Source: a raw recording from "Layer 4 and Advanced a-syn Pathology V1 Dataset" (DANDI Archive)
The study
Alpha-synuclein preformed fibrils, which seed Lewy-like aggregates, were injected into mouse primary visual cortex (V1), and neuronal calcium was imaged there in vivo months later. The collection follows layer 4 activity at 3-6 months and, in other mice, activity at an advanced stage of pathology.

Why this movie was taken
It is one of many runs, not chosen for what it shows. Live Scnn1a-Cre:GCaMP8s mouse 1001, 5 months after injection; the file does not say whether it got fibrils or was a control. The run is labelled DG, read as drifting gratings; stimulus times are not stored. Two-photon imaging of GCaMP8s, mainly in layer 4 excitatory neurons; it brightens when they fire and does not label aggregates. Left: fluorescence, fixed contrast. Right: same field, dF/F above each pixel's 30th percentile in this clip, 0% (black) to +108% (white); fine speckle is noise, embossed edges are tissue motion. 150 frames, 0.4 s apart, 0-59.6 s, each averaging 4 raw frames (10 Hz), excerpted from raw frames 649-1248 of 1500. Rigidly aligned, smoothed, downsized; bleaching not corrected. Scale not recorded; orientation may be rotated or mirrored.

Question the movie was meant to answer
Which cells in this field change in fluorescence during the visual stimulation run, when, and are any changes shared between cells?

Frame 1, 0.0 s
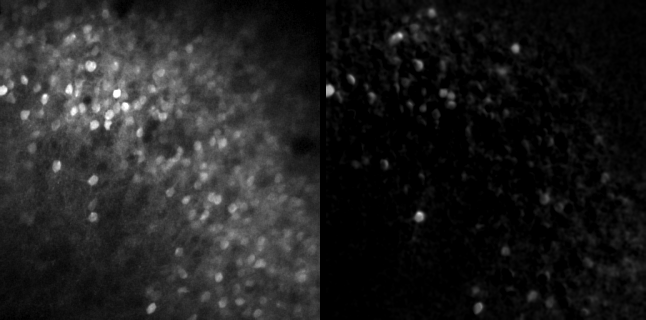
These are mainly layer 4 excitatory neurons of mouse V1, the cells that receive thalamic visual input and pass it to other layers. When one fires, calcium enters through voltage-gated channels, binds GCaMP8s and brightens the soma, so each flash reports a recent burst of spikes, blurred by the sensor's decay and the 0.4 s averaging. In healthy V1, many such cells respond selectively to grating orientation and direction, so different gratings should recruit different subsets, while arousal or locomotion can shift many together. The experiment asks whether alpha-synuclein pathology alters this activity; this mouse's group is unknown, and aggregates would not be visible.

Labelled somata crowd a diagonal band and thin out on either side, probably because the imaging plane cuts obliquely through layer 4. Cell-free dark gaps within it are probably blood vessels.

Right now activity is sparse. A few scattered neurons sit well above their own baseline, including an isolated soma on the band's sparse side and a small cluster of adjacent cells within the band, while most stay near baseline. Several bright neurons in the raw image show little dF/F, so their brightness probably reflects high expression or resting calcium. Crescent-shaped signals at some somata may be tissue motion. One frame cannot show whether the active cells share a stimulus response.

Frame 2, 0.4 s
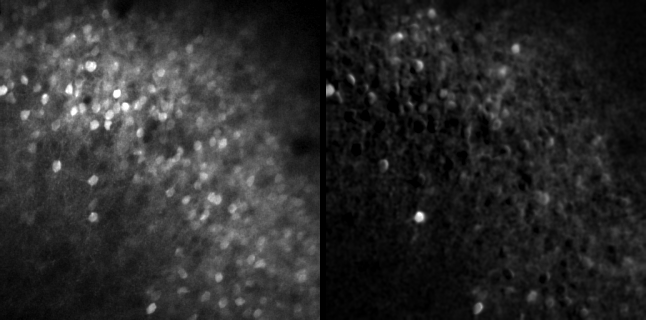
The neuropil, the mesh of dendrites and local axons between the somata, brightens together by roughly 10-15% across almost the whole field within one 0.4 s step, while many cell bodies stay at baseline and now stand out as dark, soma-sized holes. A rise this broad probably reflects many fine processes receiving or carrying activity at once, as expected from a shared visual drive or an arousal change. In layer 2/3 of mouse V1, neuropil responses to gratings are likewise coherent over at least 200 µm and more reliable than those of nearby somata [PMC5519560]. Without stimulus times the two drives cannot be told apart, but the tissue holds still in this step, so a focus shift is an unlikely cause.

Individual neurons do not follow this shared rise. The isolated soma on the sparse side climbs further, so it is still firing, and the lone bright one on the opposite flank stays elevated. In the small cluster within the band, two of the three neighbours fade while the third dims less, consistent with calcium decaying after an earlier burst. The somatic response therefore remains sparse even as the surrounding signal becomes common.

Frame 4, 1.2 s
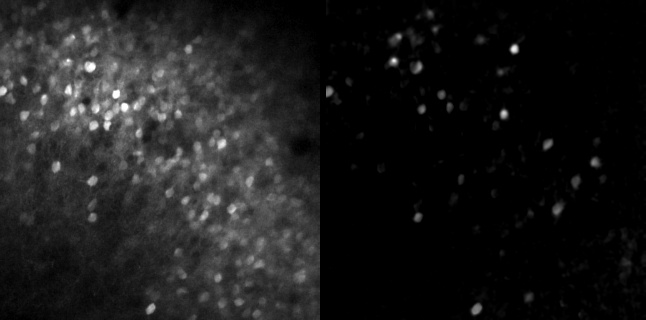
A scattered subset of layer 4 neurons fires nearly together. About a dozen somata jump within one 0.4 s step, by 0.8 s, and most are still elevated at 1.2 s, though several are already fading. They are spread along the band with silent neighbours between them, so this is a selective ensemble rather than a local wave. In healthy mouse V1, cells sharing an orientation preference are intermixed this way, so a common grating is a plausible driver, but a single event cannot separate that from arousal. The tissue shifts slightly at 0.8 s, so the weakest of these rises are less certain than the strong ones.

The isolated soma on the sparse side declines steadily as its calcium clears, whereas the lone flank cell roughly doubles its signal by 0.8 s, so it fired again.

The neuropil rise preceded the ensemble and has collapsed by 1.2 s, which fits brief shared input. GCaMP8s halves in about 0.2 s in mouse brain [PMC10060165], fast enough for such a drop, and the tissue does not move in that step, so a focus change is not needed to explain it.

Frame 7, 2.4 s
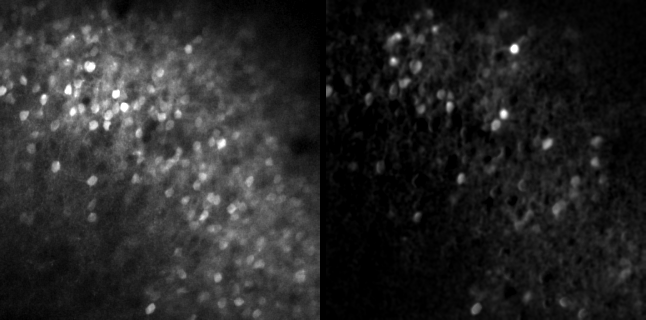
The active set is turning over rather than ending: some neurons keep firing while others drop out and new ones join. The lone flank cell and one soma within the band stay strongly elevated, longer than a single brief burst would usually last with GCaMP8s, so they are probably still spiking. A neighbour touching that band soma brightens in steps through 2.4 s, and another mid-band cell rises by 1.6 s and then holds. Meanwhile several cells of the earlier ensemble, and the isolated soma on the sparse side, lose calcium. Such staggered timing fits cells with different preferences or response durations better than one synchronous volley.

The neuropil recovers gradually from 1.6 s, mostly in the band and its opposite flank, leaving silent somata as dark holes. The slow, regional rise suggests renewed shared input, visual or arousal-related. Crescents sharpen at the same time, however, so a tissue or focus shift probably adds to it.

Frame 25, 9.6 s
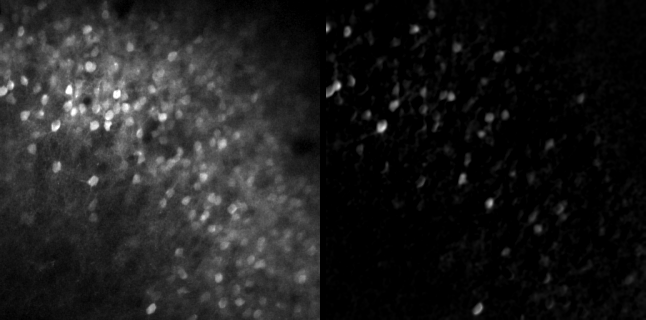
Activity passes from one sparse set of layer 4 neurons to another, with two brief moments at which many join at once. At 4.0 s the neuropil jumps across the whole field and about a dozen somata rise with it, in the upper band, at the band's far end and on the sparse side. At 6.0 s the neuropil jumps again with about ten other somata. Both rises come and go within a second or so without tissue movement, so brief shared input, visual or arousal-related, is the likelier cause.

Between these moments even touching cells take separate turns. The lone flank cell and the strong band soma stay high to 3.6 s and dim by 4.8 s, so their spiking has slowed and calcium is being cleared. By 6.0 s that soma is weak, while the neighbour it touched brightens again alongside a stronger cell beyond it. These fade in turn, and by 8.4 s another adjacent cell is active and the original soma has modestly returned. Such local turnover fits intermixed tuning, though not proven here. The isolated sparse-side soma falls silent by 4.8 s, whereas a different neuron at the band's far end fires again by 8.4 s.

At 9.2-9.6 s the tissue itself shifts and stays shifted, so some apparent newcomers, including one whose process appears, may not have fired.

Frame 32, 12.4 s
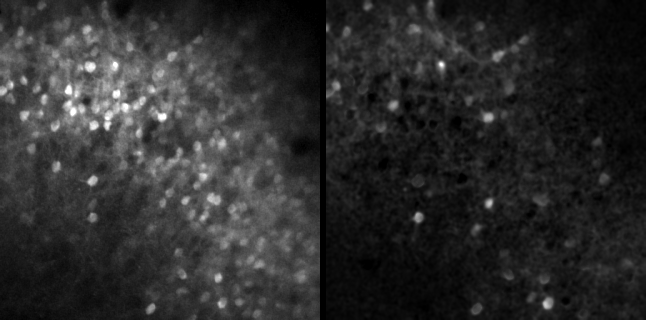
Layer 4 neurons again fire in relays, each with its own time course. One mid-band soma peaks at 10.0 s and another at 10.4 s. As the second clears, a third climbs to 11.6 s and holds, so it is probably still spiking. Late recruits overlap it: an upper-band soma rises in steps from 11.6 s, while a sparse-side neuron and one at the band's far end brighten from about 12.0 s. These staggered rises fit separate bursts better than one volley.

The neuropil then jumps by 10-20% across the whole field at 12.4 s, another broad brightening and one of the largest so far, possibly shared visual or arousal-related input. A curved process, perhaps a dendrite, lights up beside a soma in the same step, as expected if fine branches are carrying calcium. Several somata that had been modestly elevated since 9.6 s drop to baseline or become dark holes then, so the plane may have moved a little. The shift is small, however, and does not undo the lasting one at 9.6 s, so it cannot account for most of the neuropil rise or the strong late brightenings.

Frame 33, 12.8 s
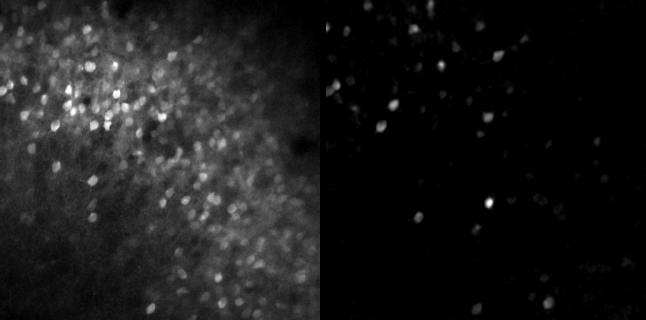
The shared neuropil signal ends almost at once, while firing neurons keep their calcium. Between the bright somata the mesh falls to or below baseline across the band and both flanks, and the silent cells no longer stand out as holes. GCaMP8s halves in about 0.2 s in mouse brain [PMC10060165], so an end to common input could produce this drop within one 0.4 s step. The curved process disappears with it, as a thin dendrite clearing calcium would, and the cell bodies keep their places, so a focus change is at most a minor contributor.

About a dozen somata outlast the collapse, so their signals are not just neuropil glow. In the upper band, one soma that showed only a faint crescent now fills in strongly beside an already active neighbour, probably a new burst. Another band soma brightens further. The recently lit sparse-side neuron dims but remains elevated, so at least part of its rise was probably real firing, with calcium now clearing.

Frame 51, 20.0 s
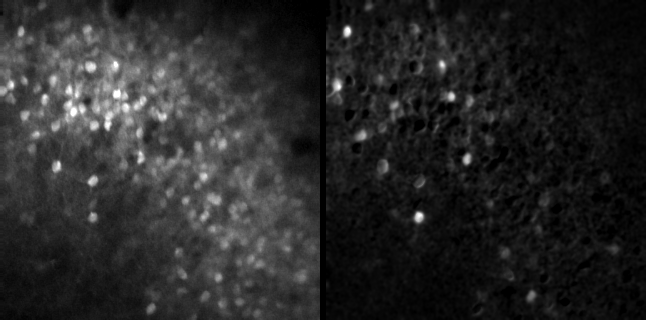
Layer 4 neurons switch on together twice, then clear at their own rates. At 14.4 s about 17 somata jump within one 0.4 s step as the neuropil rises, among them one of the paired upper-band somata, the strong lower-band soma and two mid-band cells. At 17.6 s about seven rise together, most of them repeaters from the first set. The upper-band soma shows the pattern clearly: a sudden rise, a decline over about 2 s, then a second rise and decline. That shape, with a lit dendrite at the first onset, is what bursts followed by calcium clearance produce. Common input, visual or arousal-related, could drive both onsets, though a slight tissue shift at 14.4 s leaves the weakest rises uncertain.

Durations differ between cells. One mid-band soma stays bright from 14.4 to 20.0 s, longer than GCaMP8s would hold a single burst, so it is probably spiking repeatedly. The other falls to baseline near 16.8 s and fires again from 17.6 s. The lower-band soma fades from 16.4 s, rebounds at 17.6 s and is weak by 20.0 s. A soma at the band's upper edge climbs to its highest here, and the isolated sparse-side soma, quiet until then, flares by 19.6 s.

The neuropil rises again by 20.0 s around dark soma-sized holes, but the tissue shifts in that step, which limits that reading.

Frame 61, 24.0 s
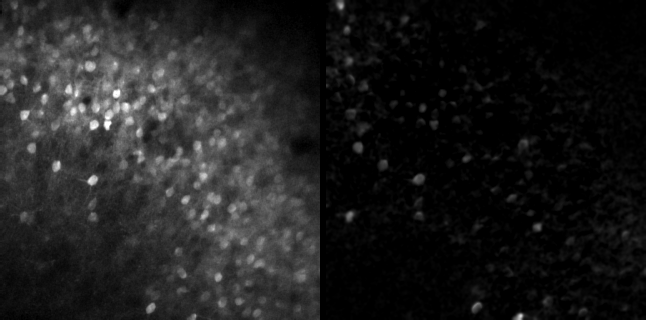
The layer 4 neurons that had been firing now clear their calcium, and the population settles into a quieter state. The upper-edge soma and the isolated sparse-side soma, both strong at 20.8 s, dim through 22.0 s and are weak by 24.0 s, so their bursts have probably ended. A soma on the band's sparse-facing edge outlasts them, peaking near 21.2 s and dropping only after 23.2 s, while a mid-band cell rises by 22.0 s, peaks around 22.8 s and fades. Firing is thus still staggered, but fewer cells replace those that stop.

The neuropil fades from the upper band by 20.8 s, yet rises modestly at the band's far end around 22.0 s before subsiding. Input could differ between regions, but a tilting or shifting plane fits better: two sparse-side somata sharpen together, with a fine process between them, and brighten modestly. Focus may therefore explain part of their rise, and perhaps the new sparse-side soma at 24.0 s.

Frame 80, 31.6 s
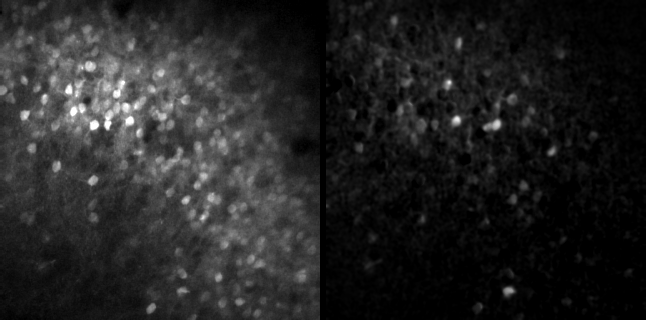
The quiet spell ends as one sparse set of layer 4 neurons hands over to another, and the new set starts nearly together. At 25.2 s the neuropil is at or below baseline nearly everywhere. A sparse-side soma at the band's edge then flares by 26.4 s and holds past 29.2 s, so it is probably spiking repeatedly. Two mid-band somata rise with it, but one fades before the other. At 27.6-28.0 s several neighbours at the band's far end brighten together. Most dim quickly, and one fires again at 31.6 s.

At 30.4 s, as the neuropil brightens across the field, about half a dozen somata that had been near baseline jump within one step. They include a touching pair beside the vessel gap, two upper-band cells and a far-flank cell. A mid-band soma joins over the next 0.8 s, and the group is still lit at 31.6 s, when the neuropil glow is mainly in the upper band and leaves silent somata as dark holes. A shared onset followed by sustained somatic signal fits renewed visual or arousal-related input. The plane moves at 28.0-29.6 s but only slightly at 30.4 s, so focus cannot explain these strong, lasting rises, though it may explain a newly visible sparse-side process.

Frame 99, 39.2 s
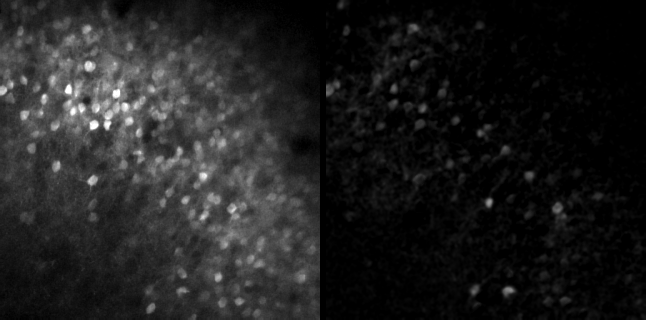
A sparse group of layer 4 neurons now stays co-active for about 5 s, then switches off nearly together. The mid-band soma and the touching pair beside the vessel gap, already lit at 31.6 s, strengthen to 34.0-35.2 s and are still strong at 36.8 s, which implies repeated spiking. The pair's members differ: the weaker one catches up by 35.2 s as its partner begins to fade. An upper-band soma joins more slowly, peaking at 35.2-36.8 s, and weaker members are spread through the band and far flank, so about 30 somata in all are raised. The strong ones decline from 36.8 s and are well down by 38.0-38.4 s, as calcium clears.

The neuropil jumps at 36.4 s, when several far-end and lower-band somata flash with it, and is back at baseline by 37.2 s as the group fades. This shared offset fits the end of a common visual or arousal-related drive better than the earlier relays did. Other cells keep their own timing: the isolated sparse-side soma fires at 32.0-32.4 s and decays over about a second, one far-end soma fades by 32.8 s, and a different one beside it fires from 34.0 s. By 39.2 s activity is weak, with a few lower-band somata newly lit.

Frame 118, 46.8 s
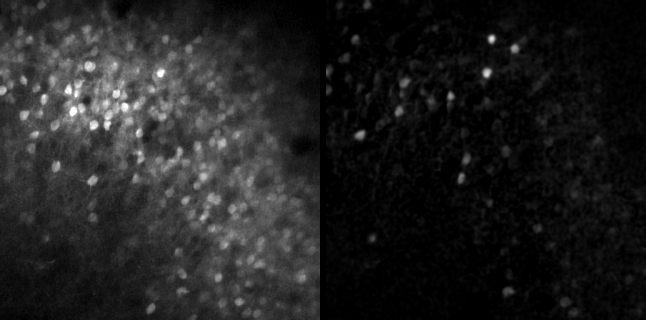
Layer 4 activity moves from the band's middle and far end to its upper part, where a few neurons fire, quieten and fire again together. Two nearby mid-band somata peak at 40.4 s and dim by 41.6 s, as after brief bursts. By 43.2 s several upper-band cells light up, including one on the flank away from the sparse side and two neighbours. All three weaken to a low at 44.8-45.2 s, then jump again at 45.6-46.0 s and remain bright at 46.8 s. If they share tuning, a repeated grating could re-recruit them, but arousal remains possible.

On the sparse side, an isolated soma flares briefly at 44.0-44.4 s, whereas another near the band is strong at 44.0 s, fades to 45.6 s and is bright again by 46.0-46.8 s.

The neuropil swings widely. It falls at 44.8 s to its lowest yet, more than 10% below its usual level in nearly every region, then brightens broadly at 45.6 s, most on the opposite flank, leaving silent somata as holes. It largely subsides by 46.8 s. The tissue shifts repeatedly between 42.4 and 45.6 s, so motion probably contributes to the trough and the rebound. The three cells' renewed rise continues at 46.0 s, when the tissue has steadied, and so is more likely firing.

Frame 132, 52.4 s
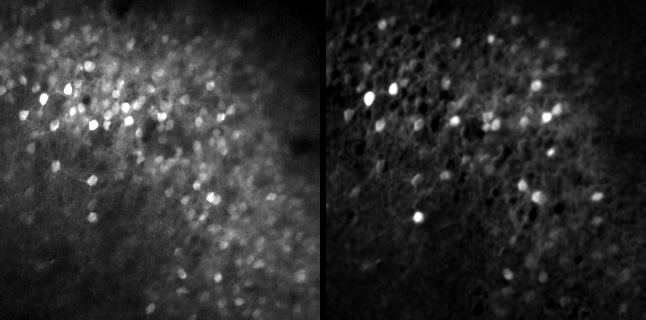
The layer 4 population re-forms a set of neurons it used earlier and enlarges it into the broadest co-active group so far. One upper-band soma rises at 48.8 s and is intense by 49.6 s. A nearby cell, modest from 47.6 s, catches up by 50.4 s. Both stay bright to 52.4 s, even when the neuropil is dark at 51.6 s, so they are probably spiking repeatedly. By 50.4 s the touching pair beside the vessel gap, the mid-band soma and somata on the far flank join them. The first upper-band soma, the pair and the mid-band soma were also the strong members of the group at 32-37 s. Of about 30 somata raised then, 22 are raised again at 50.0-52.4 s, several times as many as chance would give. Re-recruitment of one ensemble is what a repeated grating would produce, but cortical ensembles also recur spontaneously [PMC8376248].

Between 51.6 and 52.4 s, more far-flank neurons, two lower-band cells and an isolated sparse-side soma brighten together as the neuropil rises. This near-shared onset suggests common input, either a new grating or arousal. The tissue jumps at 49.6-50.0 s and again for one frame at 52.0 s, so motion probably contributes to the neuropil swings, but these somata stay lit when it settles.

The three upper-band cells that I suggested might share tuning now diverge: one persists, one fades and partly returns, and one stays dim, which weakens that idea.

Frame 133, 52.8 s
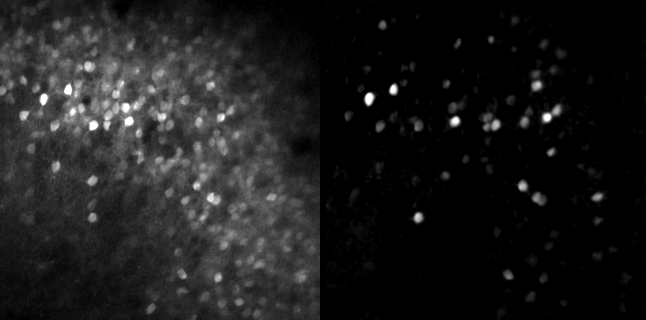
The broad co-active set outlives the shared neuropil signal, so most of it was real neuronal calcium rather than surrounding glow. Within one 0.4 s step the mesh falls to or below baseline across the whole field, yet two dozen or so somata stay lit as compact, filled bodies. The two upper-band cells, the mid-band soma and the brighter member of the touching far-flank pair hold almost undiminished, so they are probably still spiking or have barely begun to clear their calcium.

Others already differ. The isolated sparse-side soma, one of the two adjacent lower-band cells and a small far-flank neuron dim, as after shorter bursts. In the cluster beside the vessel gap, one soma stays strong while its neighbours weaken.

An end to common input could account for most of the neuropil loss. As at 12.8 s, the drop is fast but within reach of GCaMP8s, and the cell bodies keep nearly the same positions and outlines, so a focus or motion change is probably a minor contributor, perhaps to the loss of the crescents.

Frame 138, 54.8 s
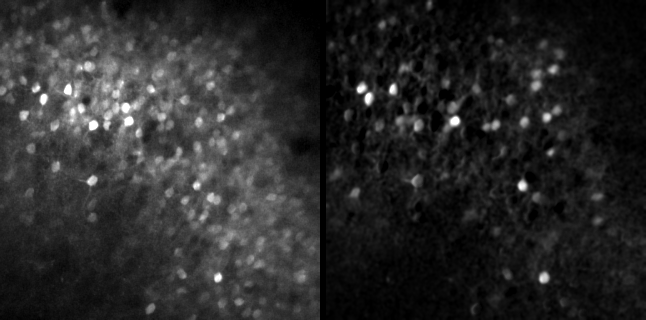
The broad co-active set breaks up into cells with separate time courses, so its members shared an onset but not a response duration. The two upper-band somata and the mid-band soma stay intense throughout, probably by continued spiking. The isolated sparse-side soma falls near baseline by about 54.0 s, and the touching far-flank pair and vessel-gap cluster dim more slowly as calcium clears faster than spiking replaces it.

Three neurons move the other way. A soma touching one of the upper-band cells rises from 53.6 s and rivals it by 54.8 s. One of the two adjacent lower-band cells dips, then surges from 54.0 s while its neighbour keeps fading, and a far-end soma climbs in steps. These opposed changes fit new bursts better than a focus shift.

The neuropil partly returns by 53.2 s and rises again at 54.0 and 54.8 s while the tissue holds nearly still, so renewed shared input is more likely than motion. The sparse-side soma appearing with its process may still be a focus effect.

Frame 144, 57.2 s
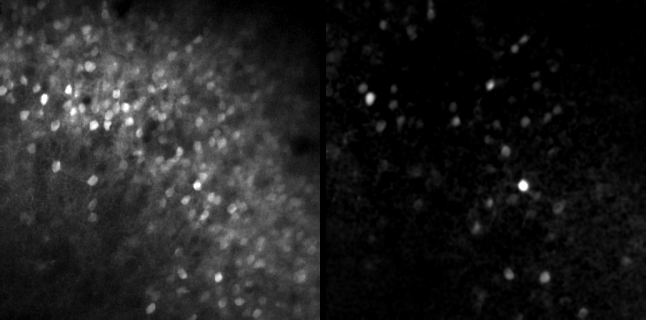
The last members of the broad co-active set clear their calcium at different rates, while smaller groups of layer 4 neurons take over. Of the upper-band cells, one stays strong to 57.2 s, probably through continued spiking, but the neighbour touching it and the other intense soma both fade by 56.0 s. The mid-band soma declines in steps, as expected once spiking slows.

One lower-band cell dims until 56.4 s and then surges by 56.8 s, still bright at 57.2 s as the surrounding mesh darkens, which favours a second burst. A far-flank pair peaks together at 56.4 s, and a far-end soma rises by then as its neighbour weakens. Another far-flank neuron brightens from 56.8 s. These staggered recruits resemble the earlier relays.

The neuropil fades from 56.8 s and falls almost everywhere by 57.2 s, so shared input may have ended. Focus also shifts, however: the sparse-side soma and its process drop abruptly after 55.6 s, which strengthens my earlier doubt about its firing.

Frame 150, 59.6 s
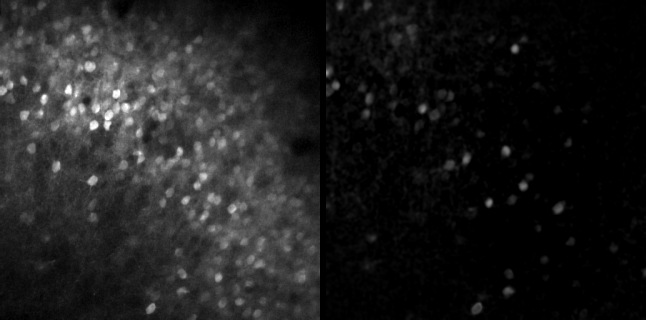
The layer 4 population ends the clip with another relay, in which calcium moves between nearby cells rather than rising in all of them. The lower-band neuron that surged at 56.8 s dims smoothly from 57.6 s to a weak signal by 59.6 s, as expected once spiking slows. A near neighbour fires as it declines, jumping by 57.6 s, peaking near 58.0 s and fading after 58.4 s, while the soma touching it brightens weakly around 58.8 s. The long-lasting upper-band cell is mostly cleared by about 58.8 s, and separate mid-band and far-flank somata peak at 58.8 and 59.2 s. These opposed time courses favour separate bursts over a focus shift.

The neuropil rises modestly at 58.4 s, then falls everywhere except the upper band by 59.6 s. Several somata near the sparse side stand out in that last step, and because the tissue holds still then, modest firing against a darker mesh is likelier than a focus change. Over this minute, sparse staggered firing alternates with shared onsets, and one group of neurons active at 31-37 s was largely recruited again from 50 s. Whether gratings or arousal drove them remains unresolved.

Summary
Layer 4 excitatory neurons receive thalamic visual input. Spiking lets calcium in, GCaMP8s brightens, and the signal falls as calcium clears. In this minute, sparse staggered firing alternated with moments when many cells switched on together. About a dozen scattered somata rose by 0.8 s, similar numbers at 4.0 and 6.0 s, and about 17 at 14.4 s, each then fading at its own rate. A quieter spell followed at 24.0-25.2 s. From 30.4 s a group formed that raised about 30 somata at 32-37 s and declined together by about 38 s.

After more relays, much of the same group returned from 50 s and grew by 52.4 s into the broadest co-active set. About two dozen somata outlasted the neuropil's collapse at 52.8 s, then faded at different rates while others fired, to 59.6 s. Cells bright for several seconds were probably spiking repeatedly. The neuropil repeatedly brightened and collapsed (0.4, 4.0, 6.0, 12.4, 30.4, 36.4, 52.4 s), usually without much tissue movement, so common input is the likelier cause. Clear tissue shifts occurred at 0.8, 9.2-9.6, 20.0-23.6, 42.4-45.6, 49.6-50.0 and 52.0 s.

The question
Largely answered for which cells and when, but not why. Individual neurons throughout the labelled band changed, along with a few outside it, and different sets are lit at 0.0, 9.6, 24.0 and 59.6 s. Many changes were shared: the onsets at 0.8, 4.0, 6.0, 14.4, 30.4 and 52.4 s, the decline at 37-38 s, and the reappearance of one group. Of 31 somata clearly raised at 32-37 s, 23 were raised again at 50-56 s, where chance would give about eight. Neuropil changes were wider still. Some weak appearances during tissue shifts may be focal, so not every brightening counts as firing. Without stimulus times or behaviour, the movie cannot show whether gratings or arousal drove the changes. Neuropil swings of similar size also occur in a spontaneous-activity run of the same mouse, so they do not require gratings. With the group unknown, the movie says nothing about alpha-synuclein's effect.

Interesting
One ensemble was recruited twice, about 18 s apart, including the touching pair beside the vessel gap, the mid-band soma and an upper-band soma. A repeated grating is a plausible cause, but visual cortical ensembles also recur spontaneously [PMC8376248]. Confidence is high for the recurrence and low for the cause. Aligning traces to grating direction over many trials, with pupil and running recorded, would test it.

The 52.4 s set shared an onset but not a duration: some upper-band and mid-band cells stayed intense to 54.8 s, while the isolated sparse-side soma was near baseline by 54.0 s. Touching neurons also often fired at different times (6.0-8.4, 57.6-59.6 s), which could reflect intermixed tuning. Input strength, adaptation, inhibition or calcium handling could differ between cells. Confidence is moderate for the observation and low for mechanism. Repeated identical gratings would show whether durations are reproducible; targeted electrophysiology could separate spiking from calcium clearance.

Neuropil brightened around silent somata, leaving dark holes (0.4, 52.4 s). Widespread input may often fail to drive these cells to spike. In layer 2/3, neuropil is likewise more coherent across the field than somata are [PMC5519560]. Confidence is moderate, because the tissue barely moved at 0.4 s and GCaMP8s halves in about 0.2 s [PMC10060165], fast enough for the collapses. Imaging several depths with a calcium-insensitive marker would exclude the remaining motion; axon-targeted sensors in thalamic neurons could identify the input.

